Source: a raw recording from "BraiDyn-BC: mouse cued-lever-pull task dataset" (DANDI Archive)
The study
The collection pairs wide-field calcium imaging of mouse dorsal cortex with behavioural measurements over 15 sessions in which 25 water-restricted, head-fixed mice learn to pull a lever with the right forelimb within 1 s of a tone and hold it for water. It was made to relate cortex-wide activity to movement and learning.

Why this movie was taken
It is one excerpt of many, from training day 1 of an awake female, VG1-GC#99 (VGluT1-Cre::Ai162, 127 days old), not chosen for its content. GCaMP6s in excitatory neurons reports population calcium through intact skull, not single cells. Left panel: blue-excited fluorescence. Right: blue minus violet dF/F, brighter = more active, against each pixel's 25th percentile in the clip, -10.4% (black) to +25.3% (white); some blood-flow signal may remain on vessels. Olfactory bulbs top, visual cortex bottom, left hemisphere left. 199 frames, 0-59.4 s, each averaging 9 raw frames (about 0.3 s), so faster events blur. Scale not recorded. Tones (0.2 s): 3.9, 8.7, 13.3 s (missed); 18.2, 38.7 s (successful pull). Water: 18.8, 39.3 s. Lever pulls mostly 18.8-34.7 and 39.3-56.3 s, with gaps; licking mainly 0.1-8.0, 18.4-36.1 and 38.5-56.4 s, with gaps.

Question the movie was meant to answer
Does cortical activity change around tones, lever pulls, licking and water, and if so where and when?

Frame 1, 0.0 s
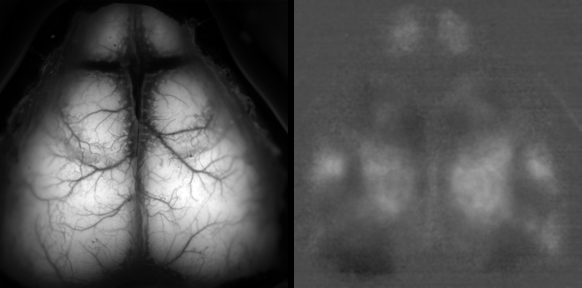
Across the dorsal cortex of this awake mouse, excitatory neurons carry GCaMP6s, whose fluorescence rises when spiking lets calcium into the cells. Each spot pools cell bodies, dendrites and axons from many neurons, mostly in upper layers. Behind the olfactory bulbs lie frontal motor areas, then somatosensory maps of limbs, trunk and face, with visual cortex at the back. Thalamic input, links between areas and callosal fibres often make matching areas of the two hemispheres active together. The session probes which areas respond to tone, right-forelimb pull, licking and water; on day 1, the tone probably means little to the mouse.

The cortex is already active before the first tone, in a regional pattern. Calcium is raised in paired medial patches, probably limb and trunk somatosensory cortex and stronger on the right, and in smaller lateral patches, perhaps face or mouth cortex. The olfactory bulbs are modestly raised, possibly with sniffing. Frontal cortex stays mostly near baseline, while posterior, presumably visual, cortex is slightly below it. Licking is logged from 0.1 s, so the pattern may reflect body or orofacial movement, but one frame cannot show this. Because baseline is each pixel's 25th percentile, dark tissue is relatively quiet, not silent.

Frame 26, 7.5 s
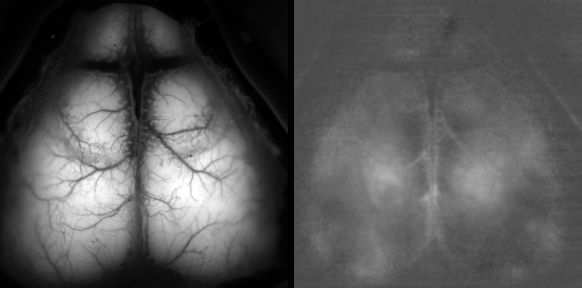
The cortex passes from broad activity through a deep trough and back within a few seconds, with no lever pull after the very start. The paired medial somatosensory patches and the lateral patches stay active early on. From 3.3 s frontal motor areas and the lateral margins join in and peak at 3.9 s; this rise starts before the 3.9 s tone, so the tone cannot have triggered it.

Activity then narrows in steps. At 4.5 s probable barrel cortex is the most active area, at 4.8 s only paired anterolateral frontal spots remain, and by 5.1 s calcium is below baseline over much of the cortex, first and longest in a compact left medial patch, probably hindlimb or trunk cortex. Licking pauses from 3.8 to 5.3 s and the load sensor is low (0.4 of its session mean), so lost movement and mouth feedback fits the fall. A response to the missed tone is possible, but one trial cannot separate these.

By 7.5 s, with licking resumed, the medial patches are active again, with weaker posterior spots, while the olfactory bulbs stay near baseline. The midline sinus and its tributaries now stand out, so uncorrected blood-volume change probably contributes there.

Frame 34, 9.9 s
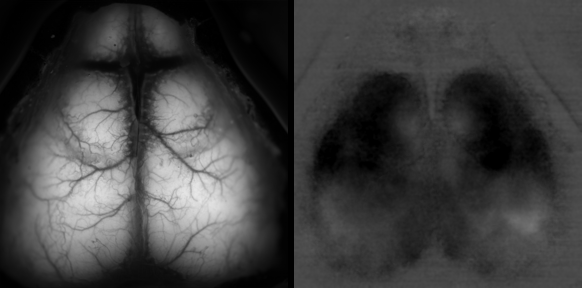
The cortex builds to a bilateral peak, then drops into a deep trough after the second tone, again with no pull. The medial somatosensory patches strengthen together to a peak at 8.1–8.4 s, and anterolateral patches, probably mouth or face cortex, join them. Licking is logged only until 8.0 s, so ongoing body or facial movement may sustain this.

Around the 8.7 s tone, a posterolateral focus strengthens, mainly on the right, and peaks near 9.0 s. It lies behind probable barrel cortex, in higher visual or association territory, and was nearly as active at 1.2 s, when no tone played, so a sound response is doubtful.

At 9.3 s probable barrel cortex is still active as the medial patches fade; by 9.6 s they have lost their activity. By 9.9 s frontal, forelimb and face territories are far below baseline, while paired medial frontal spots and the right posterolateral focus are relatively spared. The first trough also came about 1.2 s after a missed tone, but both troughs follow the end of licking too (3.8 and 8.0 s), so lost movement feedback explains them at least as well. Residual blood-volume absorption could deepen the fall.

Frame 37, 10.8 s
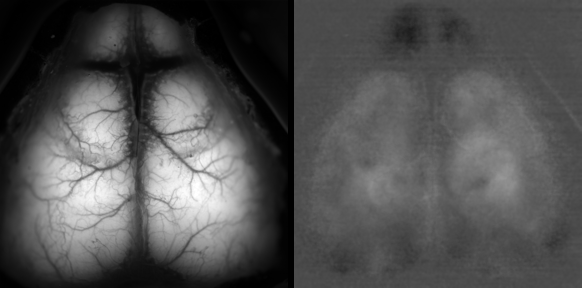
The cortex recovers from its trough in under a second, region by region, as the mouse moves again. There is no lever pull, but the lick sensor is touched at 10.5–10.7 s and the load sensor rises (1.4 of its session mean over 10–12 s), so movement is a likely cause, although recovery has begun by 10.2 s, before the logged contact. Medial frontal areas and anterolateral spots are then back near or above baseline and matching posterolateral patches, perhaps barrel or parietal association cortex, are also active. Somatosensory cortex just in front of them lags, longest in one compact right-sided spot, probably forelimb cortex.

By 10.8 s that spot has filled in. The active patches have shifted toward the midline, ending as a broad right somatosensory zone with a quieter core and a smaller left one. This could be activity spreading across neighbouring cortex or successive drive to separate areas. Posterior cortex stays below baseline until 10.5 s, while the olfactory bulbs fall further below theirs, possibly with altered sniffing.

The sinus and veins stand out briefly at 10.5 s. GCaMP6s usually decays slowly, so a trough this brief probably includes some blood-volume signal.

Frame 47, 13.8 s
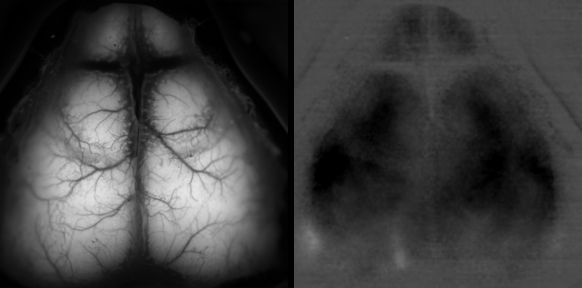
The cortex shifts its activity from somatosensory to posterior areas, then quiets in two steps, all without logged licking or pulling. At 11.4 s visual and adjoining midline cortex join the active medial somatosensory zones, and a narrow right posterolateral band, perhaps higher visual or association cortex, is strongest. Lateral face territories are meanwhile fading, and fall below baseline by 11.7 s. Front-to-back spread is possible, but so is separate drive to each area.

Posterior activity outlasts the anterior decline at 11.7 s. By 12.3 s frontal and lateral cortex are in a trough about 1 s before the third tone, so a missed tone is not needed for the quieting. The load sensor falls to half its session mean over 12–14 s, as expected if the mouse was becoming still.

Paired anterolateral frontal spots rise briefly at 12.9 s. Much of the cortex then sinks again, starting in the same 0.3 s average as the 13.3 s tone, so their order cannot be resolved, and is deep by 13.8 s. A left posterolateral focus strengthens slightly but was visible before the tone, so it is not clearly auditory; a small left posteromedial spot appears afterwards.

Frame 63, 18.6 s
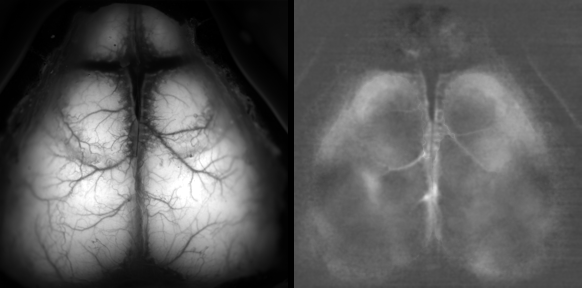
The cortex switches from a quiet, posterior-weighted state to broad frontal and face-area activity as the mouse starts licking. At 14.4 s, about 1 s after the missed tone, paired medial frontal areas jump to about 12% together with posterolateral patches, probably whisker-related motor and barrel cortex, while limb patches stay dark. The load sensor is near its lowest (0.2 of its session mean), so unlogged whisking or an internal change could explain this better than body movement. It mostly fades by 15.0 s. The same mouse shows this paired pattern at rest the day before, without tones, so a tone response is doubtful.

Compact medial patches, probably hindlimb or trunk cortex, stay suppressed until 18.0 s, at the bottom of the display range for much of that time, as expected if the body was still. Visual cortex rises modestly at 15.0–15.3 s, and most of the cortex dips again at 15.9 s.

At 18.3 s, with the 18.2 s tone and licking onset at 18.4 s, anterolateral frontal cortex rises on both sides. By 18.6 s the medial suppression has gone and a bilateral arc through frontal and face cortex is active. Its symmetry fits licking better than right-forelimb drive alone, although tone, arousal and pull preparation overlap. The bright sinus and veins suggest some blood-volume signal.

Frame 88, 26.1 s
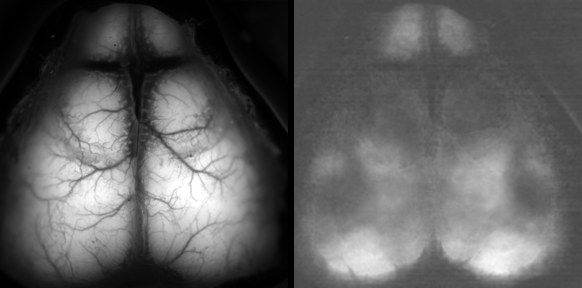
The cortex goes from frontal and face-area activity to a broad response during the pull, water and licking, then narrows to body maps before visual cortex takes over. Frontal motor, limb or trunk, and lateral mouth or face territories peak together in both hemispheres at 19.2–19.5 s, about half a second after water. Reward, licking and movement overlap, so their contributions cannot be separated.

Frontal activity fades substantially by 21.0 s, while somatosensory and mouth patches persist, as expected if sensory feedback from continued licking and lever movement sustains them. The lever is released at 21.6 s and pulled again at 22.0 s; a left patch, probably forelimb cortex, dominates at 21.9–22.5 s, which fits right-forelimb use, and frontal cortex rises again briefly at 22.8 s. Otherwise the right medial patch is usually stronger, so posture or other limbs probably contribute.

Visual cortex, low on the right at 21.0–24.9 s, jumps on both sides at 25.8 s and is strongly active by 26.1 s, without a tone, new water or a change in logged licking or pulling. Arousal, eye movement or unlogged visual input could explain this; in other mice visual cortex also activates at movement onset (PMC10592480). The olfactory bulbs climb from 19.8 s, perhaps with sniffing.

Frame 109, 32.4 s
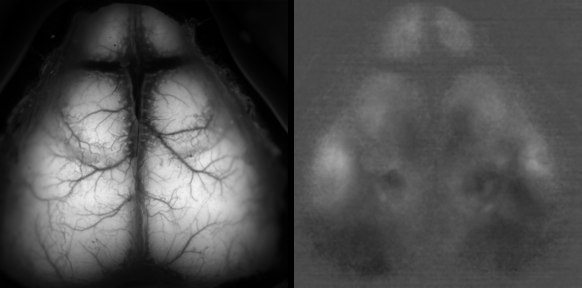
The cortex trades visual activity for frontal and body-map activity, then narrows to mouth or face areas, all without a new tone or water. Visual calcium fades over about 2 s from 26.4 s, as expected if firing drops and GCaMP6s decays slowly, and is below baseline on both sides by 32.4 s. A brief visual or arousal-related event therefore explains the earlier peak better than sustained drive.

As the lever is released at 27.1 s and briefly pulled at 27.5 s, an arc through frontal and face cortex rises, stronger on the left, which fits right-forelimb use. Medial somatosensory cortex stays active meanwhile. At 29.1–29.4 s, early in a long hold, it strengthens broadly with a right anterolateral focus, probably forelimb cortex; this would represent the left forelimb, so non-pulling limbs or posture may contribute. The bright sinus then suggests some blood-volume signal. Activity contracts to paired compact spots by 30.3 s, perhaps trunk or hindlimb cortex.

Frontal and face cortex rise again on both sides at 31.2–31.8 s. By 32.4 s lateral mouth or face patches dominate, more on the left. Licking and the lever hold both continue, so a change of posture or grip may release the limb areas while mouth feedback persists. The olfactory bulbs dip to near baseline at 31.5 s, then recover, possibly with changed sniffing.

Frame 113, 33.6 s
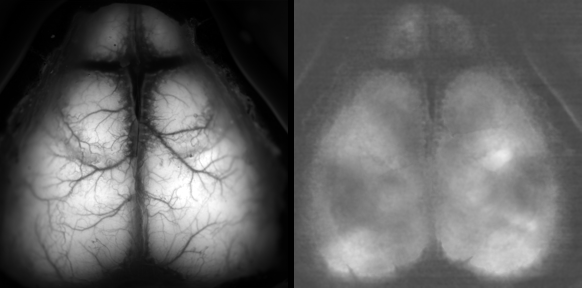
The cortex swings from narrow mouth or face activity to a broad state involving visual and limb areas in about 1 s, without a new tone or water. The lever is released at 32.9 s and licking pauses at 33.0 s, so the swing falls in a break before the next pull at 33.7 s. Posterior midline cortex, probably retrosplenial, rises first at 32.7–33.0 s, while the lateral mouth or face patches fade and visual cortex remains low. Visual cortex then jumps above baseline on both sides by 33.3 s and strengthens by 33.6 s. As at 26.1 s, arousal, eye movement or unlogged visual input could explain this.

The right anterolateral focus, probably forelimb cortex, grows from a faint spot and surges to about 21% at 33.6 s, without an equal left match. A left-forelimb or postural movement is therefore plausible, possibly part of a wider body movement around the lever release that also raises arousal. A right posterolateral band, perhaps higher visual cortex, joins in, whereas lateral territories between, probably barrel cortex, rise less. The brain itself hardly shifts in the image, so motion does not explain these local peaks. The olfactory bulbs decline.

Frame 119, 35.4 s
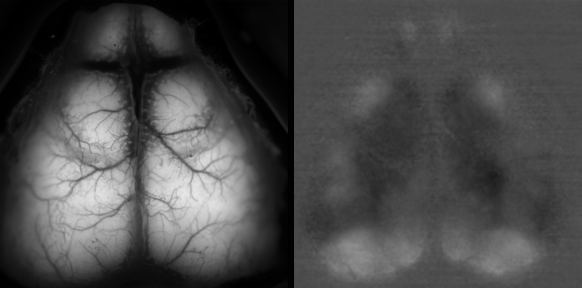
The cortex moves from whole-body activity to a quiet limb map as the logged lever pulls end at about 34.7 s. The right focus, probably forelimb cortex, weakens from 33.9 s. Paired medial patches, probably hindlimb or trunk cortex, sharpen by 34.2 s and persist to 34.5 s, which fits a movement or posture shift that involves more of the body over time.

By 34.8–35.1 s these patches fade just as licking stops (34.9 s), while the previously quieter lateral territories, probably barrel or face cortex, become active on both sides; whisking or facial movement could drive them. By 35.4 s they have largely faded, and limb and medial frontal areas are below baseline, deepest on the right. Lost movement feedback is a likely cause, though so fast a fall probably includes blood-volume signal.

Paired anterolateral frontal spots emerge at 35.4 s. Neurons in this region's mouth field fire around spontaneous licks in other mice (PMC10255067), but here the spots fall in a pause between lick contacts (34.9–35.9 s), so they do not simply report licking. Visual cortex stays raised despite the limb trough, so its activity does not simply follow body movement.

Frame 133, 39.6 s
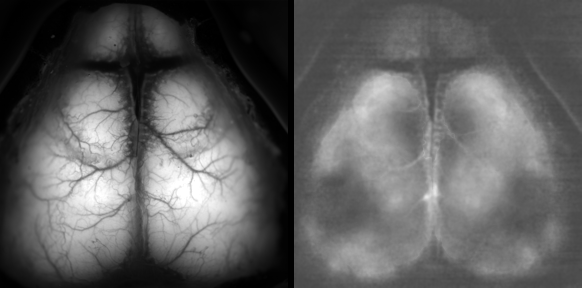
The cortex sinks into a deep quiet state once licking and pulling stop, then a frontal burst leads into broad activity around the second successful trial. Limb areas recover briefly at 36.0–36.3 s, around the last lick contacts (35.9–36.1 s). The paired anterolateral frontal spots are gone then but return at 36.9 s, again without logged licking. By 37.5 s lateral frontal, face and limb territories are far below baseline, while medial frontal cortex is relatively spared; a left posterolateral focus persists.

At 38.4 s frontal motor cortex jumps to about 10% on both sides, with probable barrel cortex, while limb patches are still deeply suppressed. This average ends as the 38.7 s tone begins and includes licking onset at 38.5 s, so the tone cannot have started it; lick preparation, whisking or a change of state are better candidates. It resembles the burst at 14.4 s.

Frontal activity continues through the tone, and by 39.0–39.6 s mouth or face and limb areas strengthen while barrel cortex fades, around the 39.3 s pull and water, consistent with added sensory feedback. This resembles the 18.2 s trial, strengthening the link to behaviour, though bright veins again suggest some blood-volume signal.

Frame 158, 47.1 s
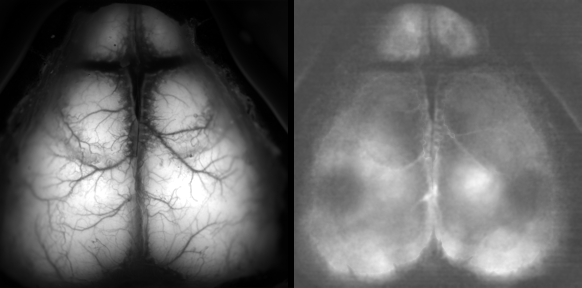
After the second reward, the cortex repeats much of the first trial's sequence: broad frontal and limb activity narrows to body maps, then visual cortex surges. By 40.8 s, 1.5 s after water, frontal calcium has dropped while compact lateral patches, probably mouth cortex, stay bright on both sides alongside medial limb or trunk patches. Tongue and jaw feedback from licking or drinking fits this symmetry. The mouth patches weaken by 43.2 s, when visual cortex is below baseline, although licking continues, and most areas are only modestly active by 44.7 s.

The long lever hold ends at 46.0 s, when a left band, probably forelimb to face cortex, and a right medial patch stand out and anterolateral frontal cortex dips below baseline. Around a brief pull at 46.4 s and a new hold from 47.0 s, limb areas strengthen and visual cortex rises sharply on both sides from 46.8 s, while probable barrel cortex stays relatively quiet. The load sensor rises to 1.6 of its session mean, so renewed movement with arousal is likely. The visual surge starts about 7.5 s after water, much as near 26 s, but two trials cannot establish a link. The olfactory bulbs again climb after reward and stay raised, perhaps with sniffing. Bright veins suggest added blood-volume signal at 47.1 s.

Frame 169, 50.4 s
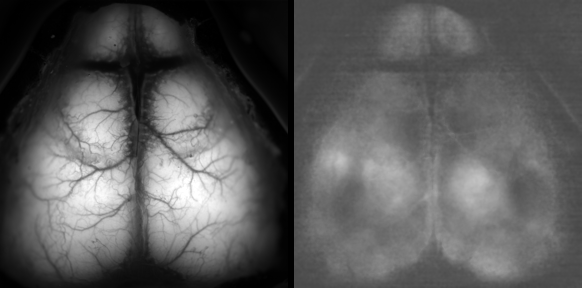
The cortex lets its visual surge subside and returns to paired body-map activity, without a new tone or water. Visual cortex peaks around 47.4–47.7 s, more on the right, falls sharply by 48.3 s and is only modestly active by 49.2 s. As after 26.1 s, this fits a brief visual or arousal-related event followed by GCaMP6s decay.

Compact lateral patches, probably mouth cortex, stand out on both sides from 47.7 s as the surroundings fade, and outlast much of the visual decline. Licking is logged without a break until 50.4 s, so steady mouth feedback could hold them up. Frontal cortex dips near or slightly below baseline at 48.3–48.6 s.

The limb or trunk patches separate by hemisphere: the left nearly fades at 49.2 s, late in a lever hold, while the right persists. Both strengthen by 50.4 s, after the lever is released at 49.7 s and pulled briefly at 50.1 s; the left one extends anterolaterally, perhaps into forelimb cortex, which fits renewed right-forelimb movement. Probable barrel cortex stays relatively quiet throughout, arguing against a uniform cortical rise. The olfactory bulbs decline by 50.4 s.

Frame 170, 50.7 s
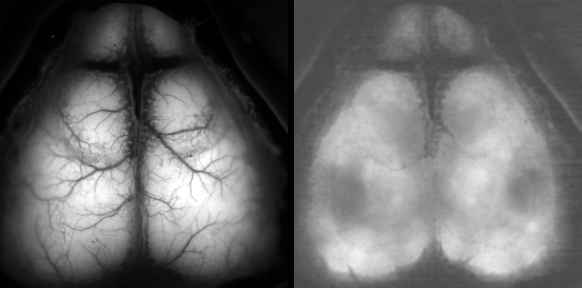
The cortex jumps from paired body-map activity to near-global activation within about 0.3 s, without a new tone or water. Mean cortical signal doubles from about 6% to 12%. Frontal motor and anterolateral face areas, modest at 50.4 s, rise steeply on both sides together with visual cortex, while the already active medial limb or trunk patches change less and partly merge into the wider rise. Licking has just paused at 50.4 s, brief lever pulls are logged at 50.5 and 50.9 s, and the load sensor averages twice its session mean over 50–52 s, its highest in the clip. So abrupt and symmetrical a recruitment therefore probably reflects a bout of body movement with arousal rather than licking.

Probable barrel cortex rises much less and remains a relatively quiet island in each hemisphere, and the olfactory bulbs do not change, so a uniform light change cannot explain this. The brain hardly shifts in the image, so motion is not the cause either, although the anterior sinus and a left vein now look dark rather than bright, suggesting some blood-volume signal. Another visual surge only 3 s after the last weakens any fixed timing to water.

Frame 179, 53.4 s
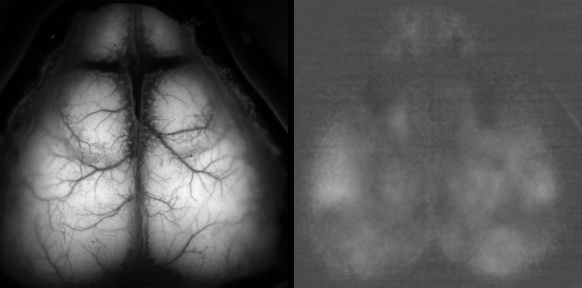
The cortex peaks and then dismantles its near-global activation from front to back, ending with activity in the whisker or face territories that had stayed relatively quiet. At 51.0 s visual cortex reaches the top of the dF/F scale on both sides, and the olfactory bulbs rise to a peak at 51.3 s, perhaps with sniffing. Frontal areas fade first, clearly by 51.6 s, while visual cortex and a right focus, probably forelimb cortex, stay strong. That focus outlasts its surroundings to 52.5 s, as it did near 33.6 s, so left-forelimb or postural movement is again plausible, though a lever pull is also logged at 52.1–52.6 s.

Probable barrel cortex stays lower than its neighbours through 52.8 s, then by 53.4 s is the most active area, more on the left, as the rest nears baseline and after licking stops at 53.0 s. A similar reversal came as licking stopped at 3.8 and 34.9 s. In other mice whisking lowers firing in about half of regular-spiking barrel neurons (PMC10860602), so movement could hold this area down and its end release it; a short bout of whisking is the alternative. The sinus and veins turn from dark to bright by 52.5 s, suggesting a delayed blood-volume contribution.

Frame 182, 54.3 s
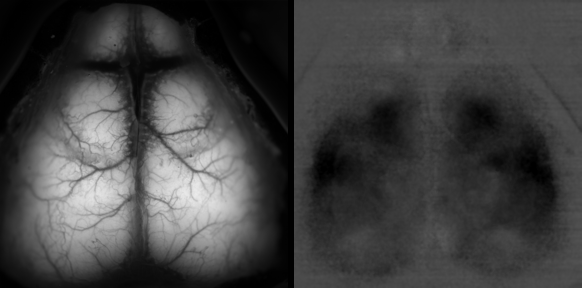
The cortex collapses from whisker or face-area activity into a deep bilateral trough within about 1 s. Probable barrel cortex loses most of its activity by 53.7 s, leaving paired limb or trunk and visual patches weakly raised while frontal motor territories dip below baseline. So brief a lateral rise fits a short whisking or facial movement, or a passing rebound after licking.

Paired anterolateral frontal spots appear at 54.0 s, stronger on the left, as lateral face cortex sinks. By 54.3 s they are gone, and frontal and lateral territories are far below baseline while midline and visual cortex are relatively spared. Similar spots preceded the troughs at 5.1, 13.8 and 37.5 s, each time without lick contacts, so they may mark a passing change of state or unlogged movement.

The trough falls in a real pause: no licking is logged from 53.0 to 54.7 s and no pull from 52.6 to 54.5 s. Lost movement feedback is therefore a likely cause. Delayed blood-volume absorption probably deepens the fall, but the sparing of visual cortex, recently the most active area, argues against that alone.

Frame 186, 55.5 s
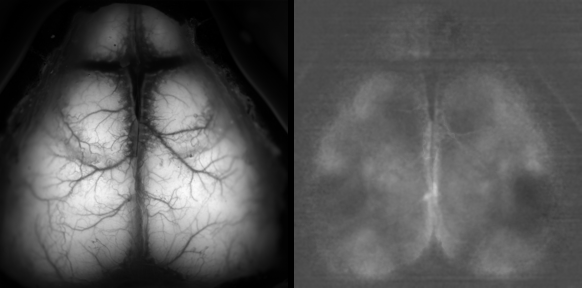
The cortex climbs out of its trough in order, visual and midline areas first and frontal and face areas last, without a new tone or water. At 54.6 s, lateral face or barrel cortex is still deep in its trough while visual cortex already edges up to or above baseline. By 54.9 s visual cortex is clearly active, more on the left, and medial limb or trunk patches follow, strongest on the left at 55.2 s.

A lever pull is logged at 54.5 s and licking resumes at 54.7 s, so recovery coincides with renewed movement. An arc through anterolateral frontal and mouth or face cortex emerges at 55.2 s and strengthens by 55.5 s, about half a second into licking, which fits mouth feedback and motor drive; arousal may raise visual cortex beforehand. Probable barrel cortex remains low, especially on the right, as in earlier movement-like episodes.

The sinus and veins brighten most at 55.2 s, after the trough, so blood volume may colour the midline recovery more than it explains the earlier fall.

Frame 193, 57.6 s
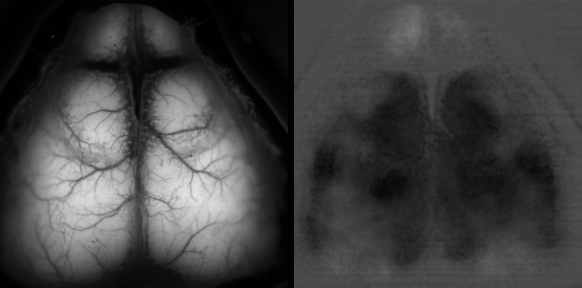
The cortex makes one last limb and visual surge as the logged behaviour ends, then falls into a deep quiet state from the midline outward. Mouth patches strengthen first at 55.8 s. Paired limb patches, probably reaching into forelimb cortex, then brighten at 56.1–56.4 s with visual cortex, while probable barrel cortex stays quiet. Pulls are logged until about 56.3 s and licks until 56.4 s, so a final movement with arousal fits.

By 57.0 s medial activity has gone, whereas mouth and visual areas persist. At 57.3 s anterolateral frontal and face cortex still stands above the sinking medial areas, again without logged licking. By 57.6 s the trough includes lateral face cortex and is deepest in a compact left patch, probably hindlimb or trunk, as expected if body feedback stopped; blood-volume signal may deepen it. Visual cortex is only near baseline.

The olfactory bulbs rise through 57.0 s and the left stays raised, perhaps with sniffing, so they do not follow the cortical collapse.

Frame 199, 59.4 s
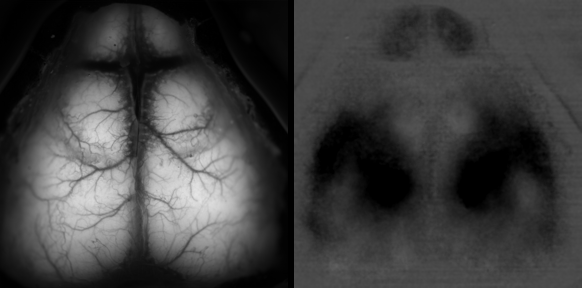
The cortex stays in its quiet state after licking and pulling stop, interrupted by one brief frontal burst. Through 58.2 s the trough deepens in mouth or face and limb cortex, more on the left, while midline areas recover toward baseline. Paired medial frontal spots emerge by 58.5 s, stronger on the right, along with a right posterolateral patch, probably barrel or neighbouring association cortex.

At 58.8 s activity fills frontal motor cortex on both sides, at about 12%, and a weaker left posterolateral patch joins. Hindlimb or trunk patches remain deeply suppressed, and the load sensor is at its lowest of the clip (0.1 of its session mean), so the body is nearly still. This pairing resembles 14.4 and 38.4 s; at 38.4 s it led into licking, here nothing is logged. Unlogged whisking or a change of internal state is plausible. Frontal activation therefore does not require logged licking or pulling.

The burst is largely gone by 59.4 s, fast for GCaMP6s, so residual blood-volume signal may sharpen its decline. Limb and face areas end in a deep bilateral trough, at the bottom of the display range. The olfactory bulbs fall below baseline from 58.2 s, before the burst, possibly with altered sniffing.

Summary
Excitatory neurons in mouse dorsal cortex work as linked motor, sensory and association areas, often active in matching left and right pairs. Their pooled GCaMP6s signal kept switching between a few regional patterns. Limb or trunk and lateral face patches were already active at 0.0 s. From about 4 to 18 s, with three missed tones, no pulls and long lick pauses, the cortex alternated between activity and bilateral troughs (5.1, 9.9, 12.3–13.8, 15.9 s). Anterolateral frontal cortex rose at 18.3 s, around tone and licking onset, then frontal, limb and mouth areas peaked together at 19.2–19.5 s, after water. In the second success frontal cortex rose at 38.4 s, before the tone, and limb and mouth areas followed by 39.6–40.8 s. Body-map activity continued through licking and pulling, with a near-global peak at 50.7–51.3 s during the strongest body movement, and visual cortex surged near 26, 33.6, 47 and 51 s. Troughs came in behavioural pauses (37.5, 54.3, 57.6–58.2 s). Brief frontal and barrel bursts came at 14.4, 38.4 and 58.8 s with limb areas suppressed, and limb and face areas ended deeply suppressed at 59.4 s.

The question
The movie answers it partly. Activity follows movement most clearly: hindlimb or trunk cortex averages about 8% while licking is logged and −1% otherwise, mouth cortex about 7% and −2%, and limb activity tracks the load sensor (correlation about 0.8 over 2 s bins). Around both successes frontal and face cortex rise on both sides before water, near licking onset, and limb and mouth areas follow with pull, water and licking. The second frontal rise starts before its tone, so it is not a tone response. The missed tones evoke no consistent response; troughs also occur without them (12.3, 54.3 s) and fit pauses in licking and movement. Tone, licking, pull and water overlap within about 1 s, so their effects cannot be fully separated. Two successes, 0.3 s averaging, unlogged movement, clipping of the deepest troughs and residual blood-volume signal limit the answer.

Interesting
1. Probable barrel cortex stays lower than its neighbours during licking and broad activation, then becomes the most active area as licking stops (4.5, 53.4 s, and partly 34.8–35.1 s). Movement may hold it down, as whisking lowers firing in many barrel neurons in other mice (PMC10860602), or whisking may follow. The reversal is fairly clear; its cause and the area's identity are uncertain. Whisker video, sensory mapping and interneuron imaging or silencing would test this.

2. Visual cortex surges on both sides without a new tone or water, often with limb areas and around lever release or body movement. In other mice it activates at movement onset (PMC10592480), so arousal is likely, but eye movement or stray light remain possible. Pupil and body tracking, with recordings in darkness, would separate these.

3. Paired anterolateral frontal spots appear near or before troughs (4.8, 12.9, 35.4, 36.9, 54.0, 57.3 s), each time without logged lick contact, and strongly in the same mouse at rest the day before. This region also fluctuates most in other resting mice (PMC10592480), so the spots may mark entry into a quiet state rather than licking, though unlogged orofacial movement is possible. Confidence is moderate for the timing, low for the cause. Aligning many sessions to the spots, with jaw video and a calcium-independent fluorescence control, would test this.

